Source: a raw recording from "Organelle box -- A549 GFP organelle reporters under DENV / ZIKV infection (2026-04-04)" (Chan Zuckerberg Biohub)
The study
Live human A549 lung adenocarcinoma cells, each well carrying one GFP-tagged organelle marker, were imaged in 3D on a spinning-disk confocal under three conditions: uninfected, Dengue virus or Zika virus. For this marker there is one well per condition.

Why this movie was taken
It is one of 9 Zika fields (well C3) in a systematic collection comparing organelles across conditions; it was not chosen for what it shows and may be uneventful. Uninfected (C1) and Dengue (C2) fields share its layout and contrast. Left: GFP-tagged NCLN, an endoplasmic reticulum marker, as a maximum projection that may not span the whole cell depth, shown with gamma 0.7; the brightest parts can saturate. Right: label-free phase reconstructed from brightfield, one plane. No channel reports which cells are infected. There are only 5 frames, at 0, 6, 12, 18 and 24 h after the first frame; filming began a few hours after virus was added (exact delay and dose not given). Cells can move, divide or detach unseen between frames. Scale 0.352 µm per pixel. Bleaching, drift and focus are uncorrected. Fields of one well may overlap and are not independent replicates.

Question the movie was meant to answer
Do the ER reporter's distribution and brightness, and the cells' shape and number, change over 24 h in the Zika-exposed well, and how does this compare with the uninfected and Dengue wells?

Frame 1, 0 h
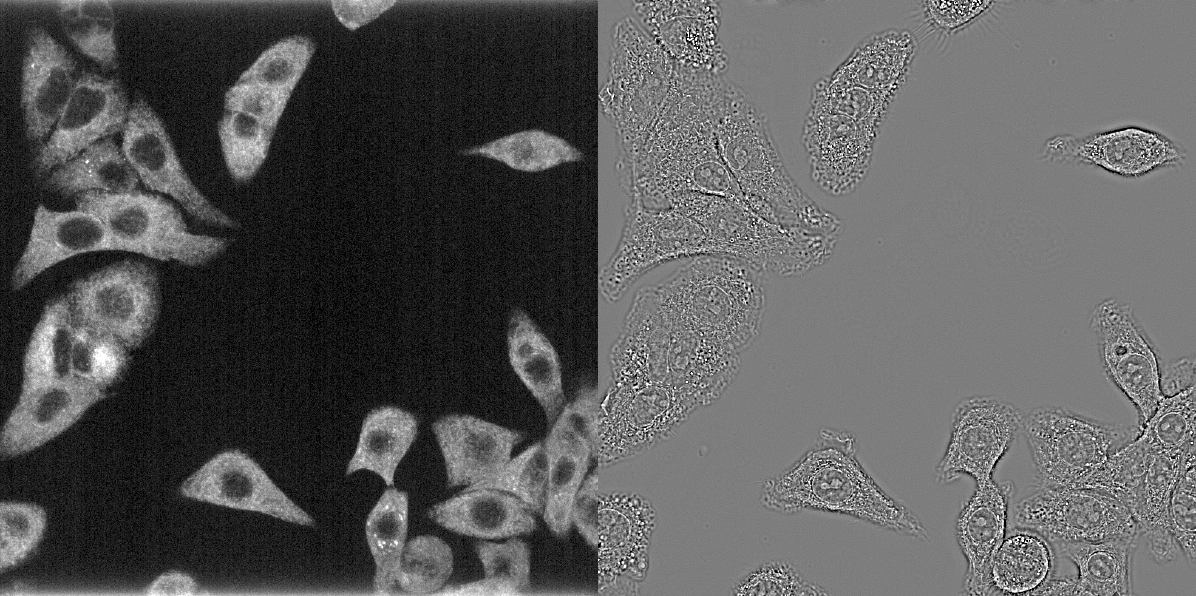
These A549 cells, an epithelial lung line, carry GFP on NCLN (nicalin), an ER membrane protein. Other work places it with NOMO and TMEM147 in a complex at the translocon, where ribosomes help multi-spanning membrane proteins insert and fold. The ER is continuous with the nuclear envelope and spreads through the cytoplasm as sheets and tubules. Zika depends on it: in other studies its polyprotein is made and threaded through ER membrane, and its RNA is copied in ER invaginations, often gathered beside the nucleus. The experiment asks whether that takeover visibly redistributes NCLN or harms the cells.

A few hours after virus addition, most cells look well spread and adherent, in small islands with bare substrate between them. NCLN fills their cytoplasm, largely spares the nuclei and outlines several as a thin rim, as expected for ER; individual tubules are not resolved. One cell in the left-hand island holds a dense NCLN patch beside its nucleus. This could be early ER remodelling, but locally thicker cytoplasm or stacked ER would look similar in projection. Two cells contain bright puncta of unknown identity. A round cell in the lower island may be entering mitosis or losing adhesion. Nothing here identifies infected cells.

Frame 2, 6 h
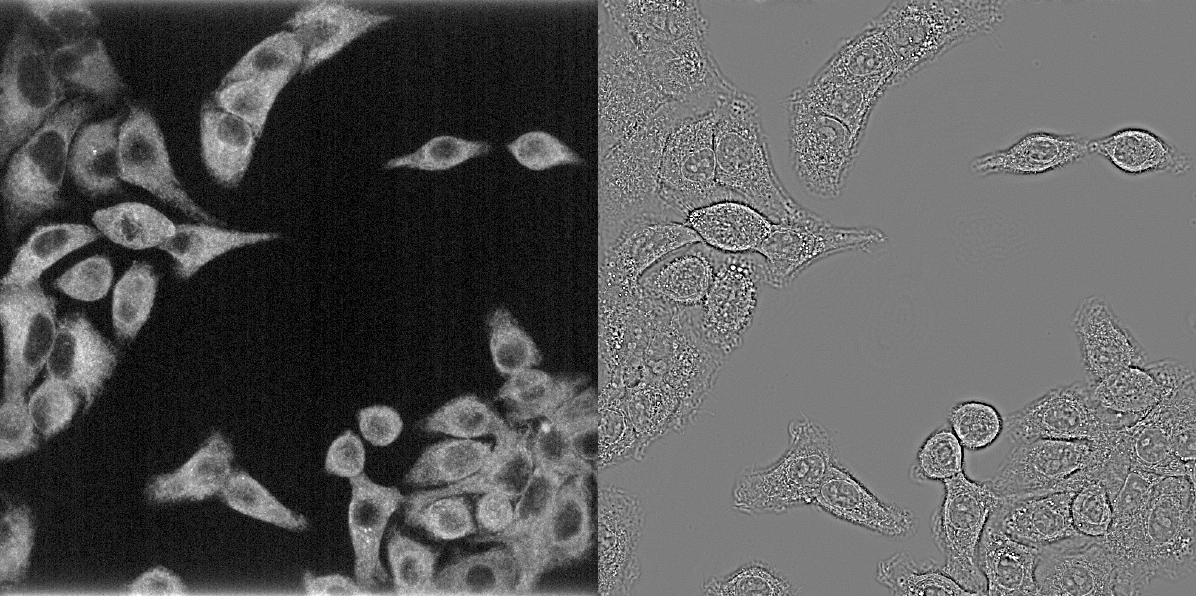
The culture is mainly proliferating, so any Zika replication has not stopped these cells from dividing. Where two isolated cells stood, one spindle-shaped and one triangular, there are now two adjoining pairs, most simply sister cells, although the divisions fell between frames. Two compact cells have replaced a broad cell in the left island and are probably daughters still respreading; the small round pair beside the lower island may be the same. One lens-shaped cell in the left island has lost its smooth nuclear outline, and NCLN surrounds a ragged central gap. This fits mitosis: in dividing cells generally, the nuclear envelope breaks down and ER membrane is kept off the chromosomes.

The dense patch of NCLN beside one nucleus has spread into a broader, weaker cytoplasmic signal, if this is the same cell. That favours transient thickness or crowding over a growing replication site. Elsewhere NCLN remains diffuse around clear nuclei, with no consistent ER collapse, but early infection could look the same.

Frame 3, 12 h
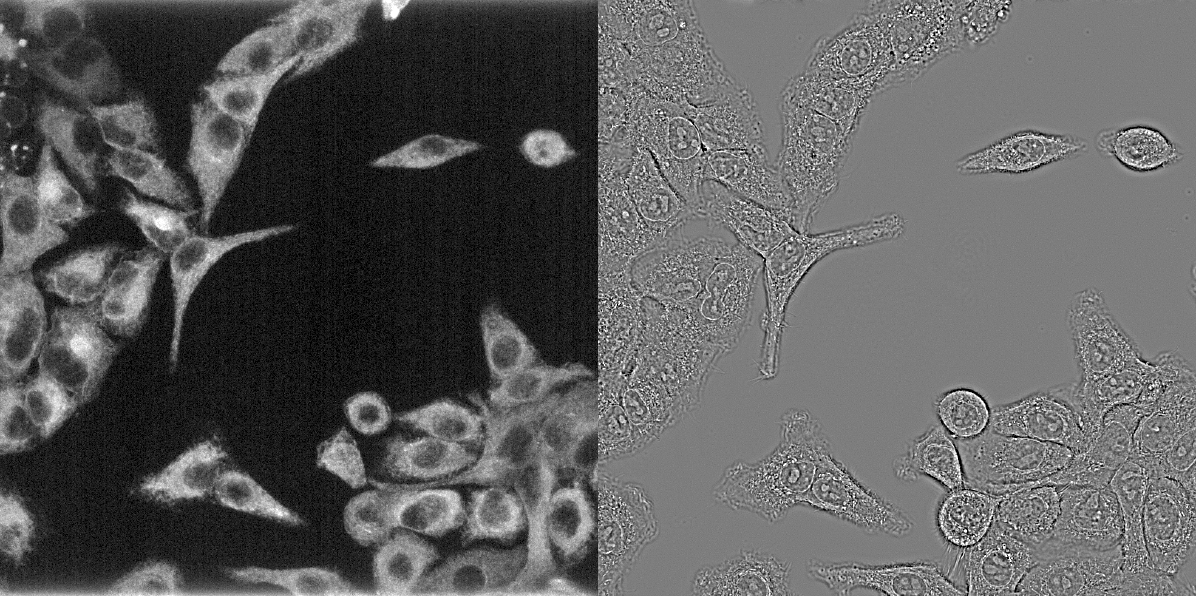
NCLN is now concentrating beside the nucleus in several cells at once, the first change here that resembles Zika remodelling of the ER. In the left island, at least three cells hold a compact dense NCLN patch against one side of the nucleus, and in two the nucleus is curved or flattened around it. In Zika-infected HeLa cells, ER membrane gathers in just this place as viral RNA rises [PMC10754076]; the nuclear bending is probably mechanical. One patch lies where the 0 h patch had spread by 6 h, so if this is the same cell, its ER has condensed again and transient thickness explains it less well. Two uninfected fields at this time show few dense spots, so crowding or recent division alone is an unlikely cause. The NCLN collars around several lower-island nuclei are weaker evidence, because uninfected cells form them too.

The mitotic cell is no longer recognisable; the patch-bearing cell near its site may be a daughter. Another lower-island cell has rounded and lost its clear nuclear outline in phase, so it may be entering mitosis, while the smaller round cell keeps its nucleus. At the left edge, faint nuclear rims with bright puncta lie within cells that phase shows spread, so these are probably weakly expressing cells. Most cells remain attached.

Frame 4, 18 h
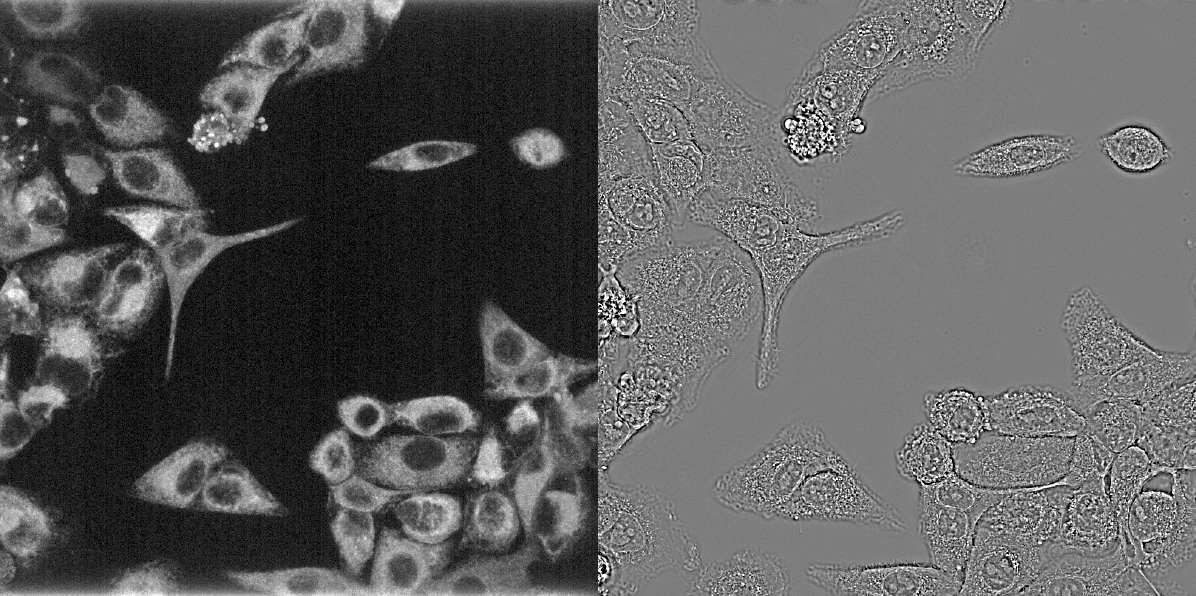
The ER is now drawing inward in the patch-bearing cells of the left island, which strengthens the case for Zika remodelling. Their NCLN masses have persisted and mostly broadened since 12 h without becoming brighter. In one cell the mass lies against the nucleus with strands radiating outward, and in another the nucleus still curves around it. NCLN is sparse in the outer cytoplasm although phase shows it still spread, so the ER has probably redistributed without the whole cell rounding up. Persistence for 6 h argues against transient thickness, but ER stress could look similar. Dense juxtanuclear NCLN has also appeared in several lower-island cells, so the change is no longer confined to one island.

Division probably continues beside this: the cell that had rounded in the lower island is replaced by two small adjoining cells, each with a nucleus. Cells are also dying. The tapered cell ending the upper island has become a blebbing, granular body packed with NCLN-bright vesicles, which fits apoptosis, and similar granular bodies have appeared at the left edge. That cell had no compact patch at 12 h, so patches need not precede death. One lower-island cell is broad and unusually smooth in phase, perhaps swollen. The triangular and spindle cells keep diffuse NCLN, which would fit uneven infection.

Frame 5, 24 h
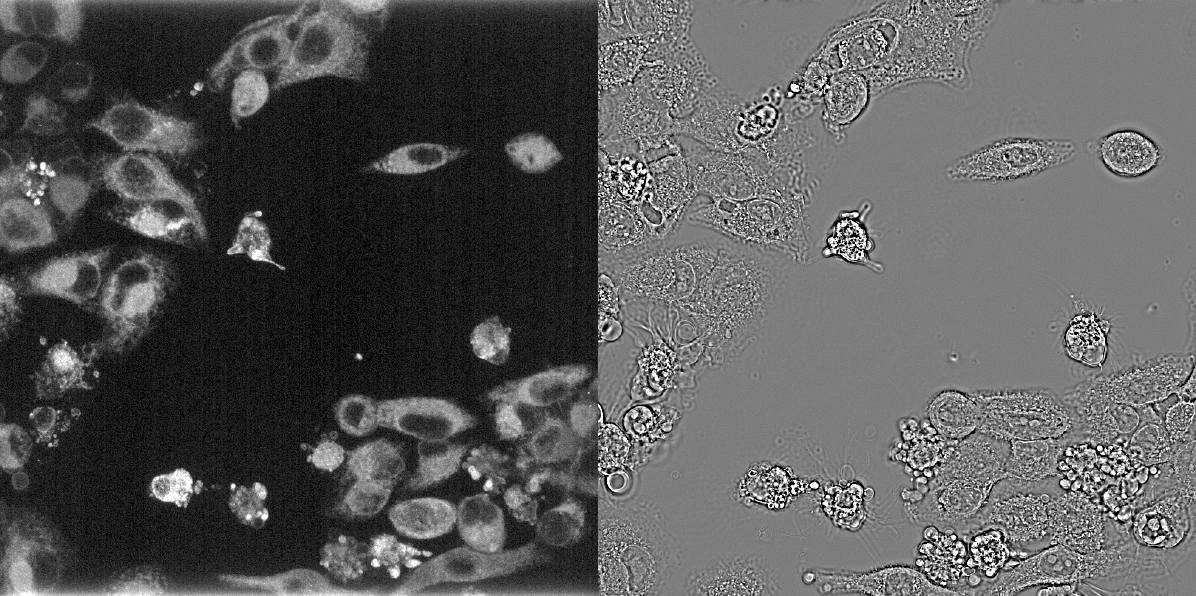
Cell death has spread through the culture, and it is the largest change of the movie. Both triangular sister cells and the long-armed cell beside the left island, all well spread with diffuse NCLN at 18 h, have collapsed into small blebbed bodies, some trailing the thin threads left by retracting cells. At least five lower-island cells have done the same. This fits apoptosis. NCLN is brighter in some bodies, probably because the ER is compacted, and no brighter than in living cells in others. Diffuse NCLN at 18 h therefore did not predict survival, though these deaths do not show that those cells were infected.

At least three patch-bearing cells of the left island survive. Two neighbours hold smoother, more sharply bounded masses against indented nuclei, and a third beside them holds a very bright one, as expected if ER remodelling continues. The cell with radiating strands at 18 h has apparently broken into vesicles around a bright core, and a dense wedge of NCLN in the lower island has given way to a blebbing body. Patches therefore neither require nor prevent early death. The isolated spindle and round cells persist, but one of the two small round cells beside the lower island, probable sisters, has blebbed while the other remains intact.

Two uninfected fields imaged the same way keep spreading with little blebbing, so imaging damage alone is an unlikely cause. Virus-induced death is plausible, and in other work Zika-exposed A549 cells begin to round about 24 h after infection [PMC9431523].

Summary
The ER makes membrane proteins, and Zika depends on its membranes to make viral protein and copy RNA. NCLN sits at ER sites where multi-spanning proteins are inserted. At 0 h most cells were spread, with NCLN through the cytoplasm and around nuclei. One already had a dense patch beside its nucleus. By 6 h two isolated cells had become probable sister pairs, and another looked mitotic, so the culture was still proliferating. At 12 h several left-island cells held compact NCLN masses beside the nucleus, some with indented nuclei. By 18 h the masses had broadened, outer cytoplasm held little NCLN, dense NCLN had appeared in lower-island cells, one more cell had probably divided, and blebbing cells had appeared. By 24 h death was widespread: both triangular sisters, the long-armed cell and at least five lower-island cells were shrunken and blebbed, as in apoptosis. At least three left-island cells with masses survived. The sequence fits Zika remodelling followed by death, but infection was never identified.

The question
Yes for distribution, shape and survival in this field; the comparison supports a virus effect but cannot prove it. NCLN changes from mostly diffuse (0 and 6 h) to juxtanuclear masses (12 h onward). Spots more than twice as bright as a typical cell rise from 3 to 15, some of them dying bodies. A second Zika field goes from 2 to 19, while two uninfected fields stay at 3 to 5 at the start and 4 at the end. Two Dengue fields start higher, at 7, and end at 13 and 14; in one, many are evenly bright cells rather than masses. Overall brightness does not rise: typical signal within cells falls by about a fifth here and in the other Zika field, 13 to 18% in uninfected and about 10% in Dengue fields, so bleaching or spreading may contribute. NCLN-covered area grows from 29 to 37% of the field by 12 h and returns to 29% by 24 h. It rises steadily without virus (28 to 54% and 36 to 61%) and stalls after 18 h in the other Zika and both Dengue fields. Blebbed, granular area at 24 h is about 3,200 µm² here, 480 in the other Zika field, 310 and 1,760 in Dengue, and about 80 and 140 uninfected. Masses therefore recur in the Zika well, whereas the extent of death varies by field and also occurs with Dengue. With one well per condition, well effects remain possible; cell loss is inexact because cells cross the field edge.

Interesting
1. ER masses neither require nor prevent early death. At least three cells with masses survive at 24 h, others with masses die, and cells without compact masses die too. Masses could be replication sites, ER stress or a tag effect. Zika replication compartments in HeLa hold about half of the cell's ER and form rapidly from 16 h after infection [PMC10754076], a similar place and probably a similar time. The 0 h patch lies where a mass sits at 12 h, in what may be the same cell. Confidence: moderate for the lack of a simple link, low for the cause. Test: stain NS3 and dsRNA after live imaging, add electron microscopy, and compare a second ER marker.

2. Probable sisters often, but not always, share fate. Both triangular sisters die between 18 and 24 h; the spindle and round pair both survive; two left-island sisters both form masses and survive. In the small round pair beside the lower island, one blebs and the other persists. Sisters may inherit infection or a similar death threshold, or share a neighbourhood. Confidence: low, with four inferred pairs. Test: track many lineages at short intervals with a Zika reporter, comparing sisters with unrelated neighbours.

3. One lower-island cell is broad and unusually smooth in phase at 18 h, perhaps from swelling or flattening; its fate is unclear. Confidence: low. Test: frequent 3D volume imaging with a membrane-integrity dye and caspase reporter.

